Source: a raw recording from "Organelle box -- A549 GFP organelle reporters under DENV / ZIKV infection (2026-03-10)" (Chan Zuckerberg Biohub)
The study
Live A549 human lung adenocarcinoma cells, each well carrying one GFP-tagged organelle marker, were imaged in 3D every 6 h on an Andor Dragonfly spinning-disk confocal under Dengue virus infection, Zika virus infection or no infection (two control wells).

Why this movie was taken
It is one field of well D5 (Zika virus), one of 16 Zika fields filmed with this marker; 16 Dengue and 29 uninfected fields share its layout and fixed contrast. The collection allows organelle markers to be compared across conditions; this field was not chosen for what it shows. Left: GFP-tagged G3BP1, a marker for stress granules, as the archive's maximum projection, which may not span the cells' whole depth; gamma 0.7, reduced in size, brightest parts can saturate. Right: label-free phase, one plane, reconstructed from brightfield. Four frames, at 0, 6, 12 and 18 h after the first; filming began a few hours after virus was added, exact delay and dose not given. Scale 0.353 µm per pixel. No channel reports which cells are infected. Cells can move, divide or detach unseen between frames. No correction for bleaching, drift or focus was added.

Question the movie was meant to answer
In a well given Zika virus, does the distribution or brightness of G3BP1, or the cells' shape and number, change over 18 h, and in which cells?

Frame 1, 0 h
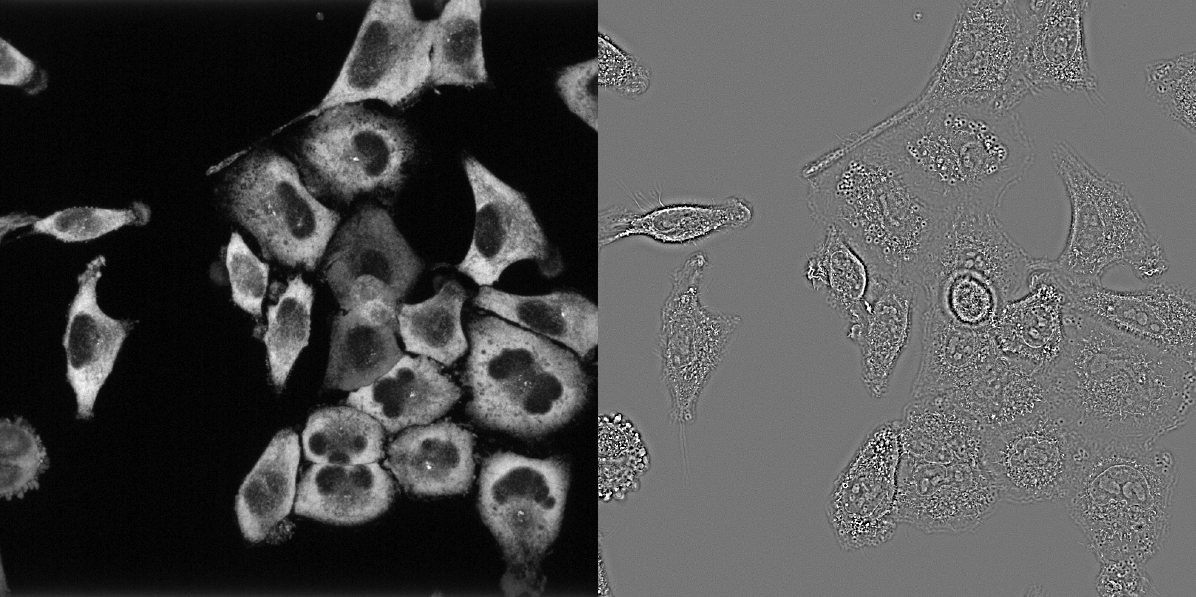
These A549 cells keep most of their G3BP1 dispersed in the cytoplasm, as expected when translation is not broadly arrested. G3BP1 is an RNA-binding protein; when stress kinases such as PKR, which senses double-stranded RNA, phosphorylate eIF2α, mRNAs leave ribosomes and G3BP1 condenses with them into stress granules. Zika replicates its RNA in ER-derived compartments and, in other studies, often blocks granule assembly and binds G3BP1. So infection here could bring granules, continued dispersal, or cell damage without granules.

At the first time point G3BP1 fills the cytoplasm and is largely excluded from nuclei, with small gaps where vesicles or droplets probably displace it. Several cells hold a few tiny bright specks, mostly beside or between nuclear lobes; these are too few and too clustered to look like a classic stress-granule response, and may be small condensates or aggregates of the tagged protein. Two adjoining central cells are dimmer, probably from lower tag expression. Several cells have lobed or paired nuclei, and two spread cells carry many perinuclear vesicles in phase. Most cells are flat and attached, but one rounded cell lies over the dim pair and another at the field edge is blebbed. Neither feature identifies infection.

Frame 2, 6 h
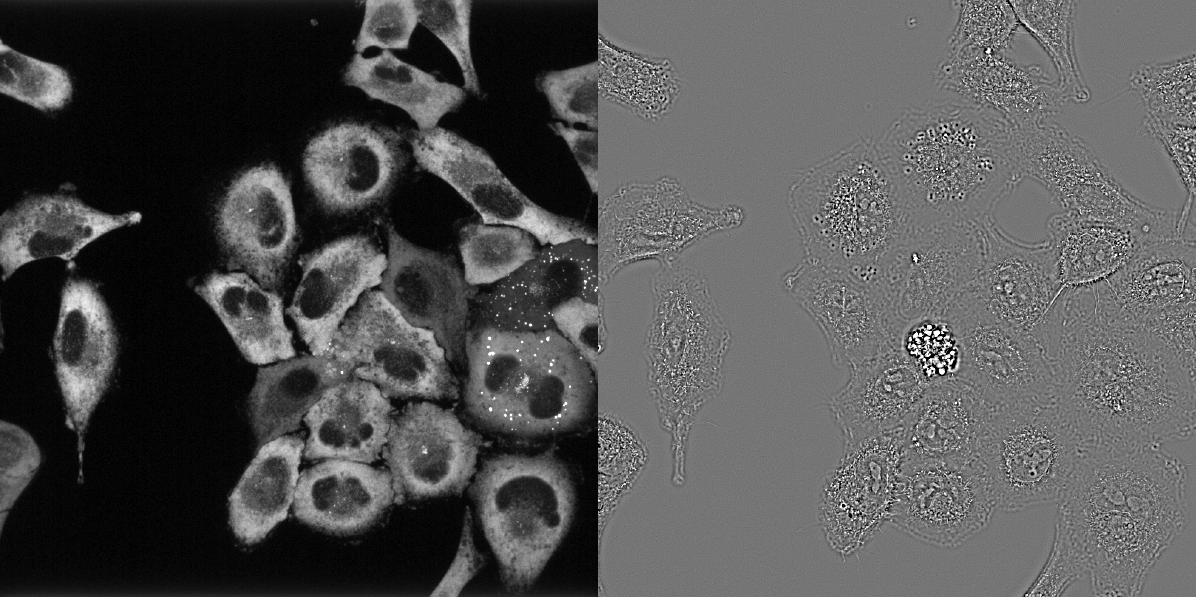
Two adjoining cells at the right have switched to a condensed G3BP1 state, while most others keep it dispersed. The large binucleate cell, diffuse apart from a few specks at 0 h, now holds about thirty compact round foci across its cytoplasm, typically near 1 µm wide, plus a denser cluster between its nuclei. Its remaining diffuse G3BP1 is roughly a quarter dimmer, as recruitment into foci would cause, though lower tag levels could contribute. Its neighbour is dimmer still with smaller foci; I cannot tell whether it was there before.

The cell-by-cell pattern fits an RNA-triggered response, and uninfected fields show only sparse specks at this time. Two routes are plausible. eIF2α kinases such as PKR would build stress granules, and some Zika-infected A549 cells do phosphorylate eIF2α (PMC13288479). RNase L instead degrades mRNA and yields small, round G3BP1 bodies; in A549 cells given double-stranded RNA it blocks ordinary stress granules (PMC7008361). The small, separate foci lean toward the second, but neither pathway nor infection is shown. The binucleate cell stays spread, so condensation is not accompanied by collapse.

The rounded cell, if the same one, is now a coarsely vesiculated body with little G3BP1, probably dying. The blebbed edge cell looks smoother, arguing against irreversible death there. The dim pair has separated as cells moved between them.

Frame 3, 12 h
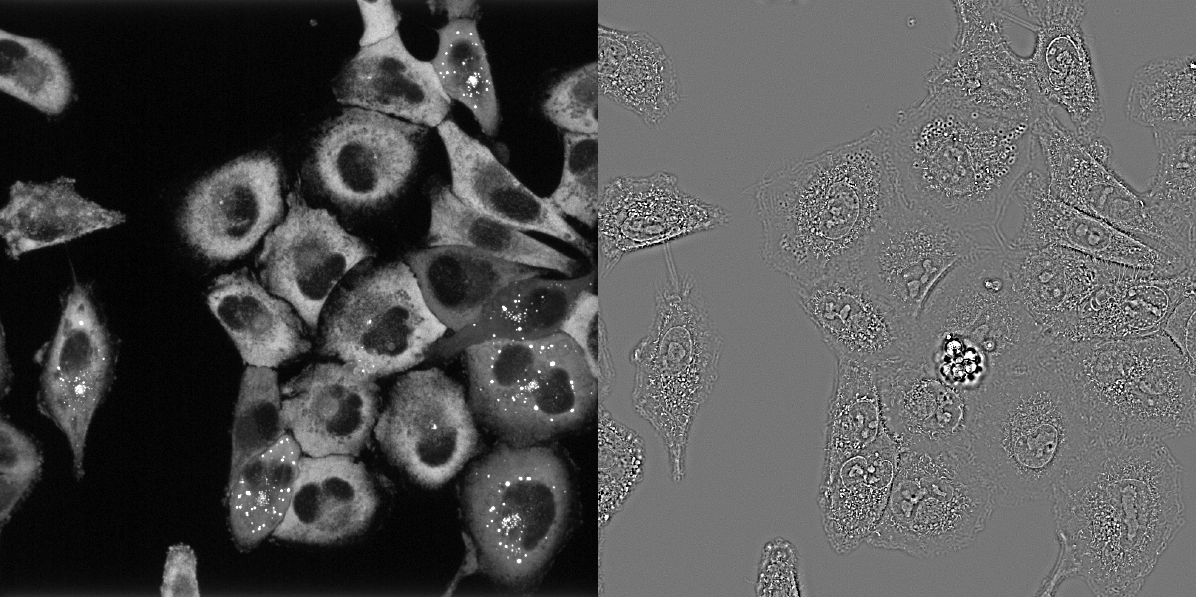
G3BP1 condensation has spread from two cells to about six, and the earlier two have not reverted. The large cell at the lower right, a cell at the lower edge of the cluster, the isolated spindle-shaped cell and one near the top were largely diffuse at 6 h; each now holds many bright foci, often with a dense group beside the nucleus. Diffuse G3BP1 has fallen by nearly half in the spindle-shaped cell and by about a quarter in the lower two, as recruitment predicts. However, a granule-free cell in the lower cluster has dimmed by nearly a fifth, so reduced tag synthesis or cell spreading probably contributes.

Conversion in separated cells fits each crossing its own threshold, probably as viral RNA accumulates, better than a uniform medium stress; uninfected fields still show only sparse specks, but which cells are infected remains unshown. Juxtanuclear grouping may reflect microtubule transport or nearby replication sites. Whether foci persist or dissolve and reform between frames is unknown.

Granule-bearing cells remain attached and spread. The vesiculated body keeps its width of about 20 µm, but its vesicles are fewer and larger, as in a dying cell whose compartments swell or merge; specks beside it may belong to debris or to the cells beneath. The two vesicle-rich cells keep G3BP1 diffuse and nearly as bright, so vesiculation does not predict condensation.

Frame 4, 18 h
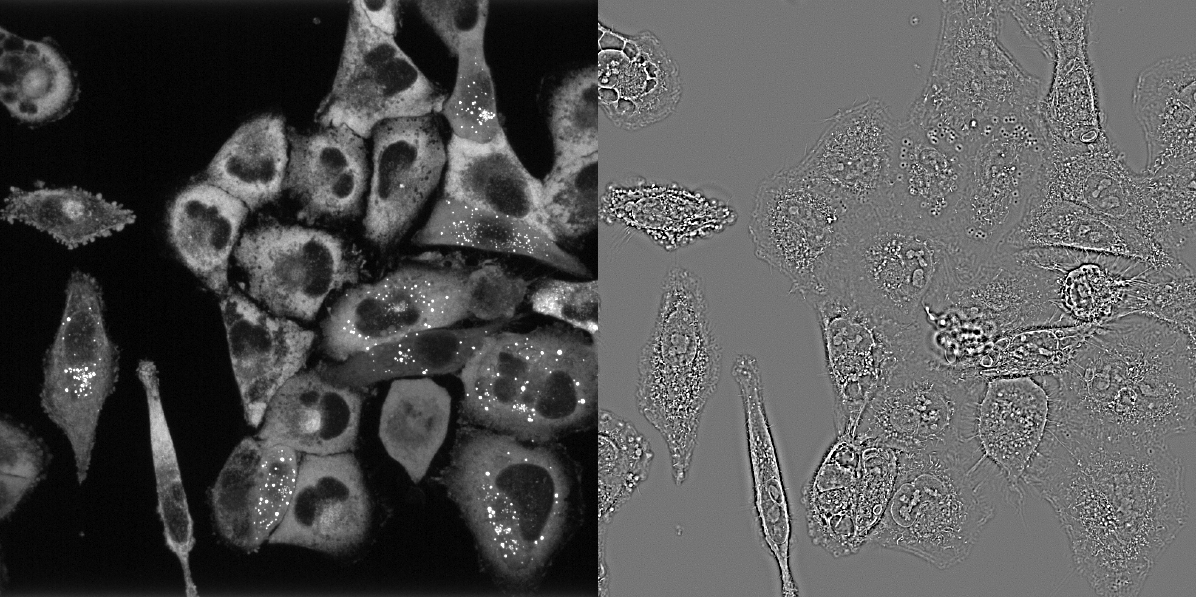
G3BP1 condensation continues to spread, now reaching at least eight cells, and all six earlier ones still hold foci. One new responder is an elongated cell in the upper right, with many small foci around its nucleus; the other is probably the central cell that was bright and diffuse at 12 h. An edge cell beside the original pair has turned bright and grainy and may be a ninth. Diffuse G3BP1 falls in the central responder, but also in several granule-free cells, so recruitment is not the only cause.

Damage has now spread too, mostly in cells without granules. The upper-left edge cell has large vacuoles that exclude G3BP1. The other cell of the original dim pair has probably drawn in beside the lower-edge granule cell, packed with similar vacuoles, while its former partner is probably the rounded, vesiculated body beside the central responder. A triangular cell near the cluster's left margin has smaller gaps, and the left-edge cell above the spindle-shaped one has shrunk and blebbed. Zika causes ER-derived vacuolation in other cells (PMC9555206); here neither the vacuoles' origin nor their cause is shown. Most granule-bearing cells stay spread, so damage seems separable from condensation.

Each of the two vesicle-rich cells appears replaced by a pair, probably through unseen division, with G3BP1 still dispersed. A lower central cell has contracted onto retraction fibres and lost clear nuclear exclusion of G3BP1, suggesting mitosis, though injury is possible.

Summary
G3BP1 moves between a dispersed cytoplasmic pool and RNA-protein condensates. It usually condenses when stress kinases halt translation and release mRNAs from ribosomes, or as small bodies when RNase L degrades RNA; in A549 cells given double-stranded RNA the second route dominates (PMC7008361). At 0 h nearly all cells kept G3BP1 dispersed, with only a few specks. By 6 h two adjoining cells held many foci, by 12 h about six cells did, and by 18 h at least eight. No converted cell that could be followed had reverted at a later frame. Diffuse G3BP1 usually dimmed as foci appeared, but several granule-free cells dimmed too, so reduced tag synthesis or spreading probably adds to recruitment. The staggered onset suggests that each cell crossed its own threshold, possibly as viral RNA accumulated.

Most granule-bearing cells stayed spread. Two vesicle-rich cells kept G3BP1 dispersed and probably divided by 18 h. One rounded cell became a vesiculated, probably dying body by 6 h, and its vesicles coarsened by 12 h. By 18 h damage was commoner, mostly without granules: large vacuoles in an edge cell and probably in one of the original dim pair, rounding of its partner, and blebbing of another edge cell.

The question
The movie answers the question partly. G3BP1 distribution clearly changes in a subset of cells: the binucleate cell and its neighbour at 6 h, four more at 12 h, and about two more at 18 h. Diffuse signal falls in most of these and in some others, but saturated foci and projection prevent a measure of total G3BP1. Shape changes come mainly at 18 h and mostly in granule-free cells. Cell number shows no clear collapse, with probable divisions and at least one probable death, but movement across the field edges prevents a reliable count. Four uninfected fields from two wells show neither spreading foci nor comparable large vacuoles over the same 18 h, whereas a second field of this Zika well shows both. That ties the response to the Zika well, but with one such well and no infection marker it cannot say which cells are infected or prove the virus caused each change.

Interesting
1. Two lower-cluster cells at 18 h have a smooth, G3BP1-rich patch beside the nucleus, without many foci; a faint zone was already present in one at 12 h. The vacuolated and blebbed edge cells have similar round zones. In A549 cells, Zika replication vesicles cluster on one side of the nucleus in an aggresome-like body (PMC13288479), and G3BP1 was found with isolated Zika replication complexes in other work (PMC6613768). G3BP1 may be gathering there, though thicker cytoplasm could look the same. Confidence is moderate for the patch, low for its identity. Staining for double-stranded RNA, NS3 and vimentin, in single optical sections, would test it.

2. Foci persist but rearrange. In the binucleate cell the cluster between nuclei at 6 and 12 h is looser at 18 h, with some large foci; in the lower-right cell the compact group spreads into a longer band beside the nucleus. Fusion, transport or repeated assembly could explain this. Rearrangement is fairly certain, its mechanism is not. Minute-scale imaging with nocodazole, plus PKR or RNase L knockout, would help.

3. Early specks do not reliably predict conversion. The binucleate cell had them and converted by 6 h, but a round lower-central cell kept specks without broad condensation through 12 h, and uninfected cells carry the same specks throughout. They may be tag aggregates. Confidence is moderate to high that they are unrelated to infection; poly(A) RNA and endogenous G3BP1 staining would show what they are.

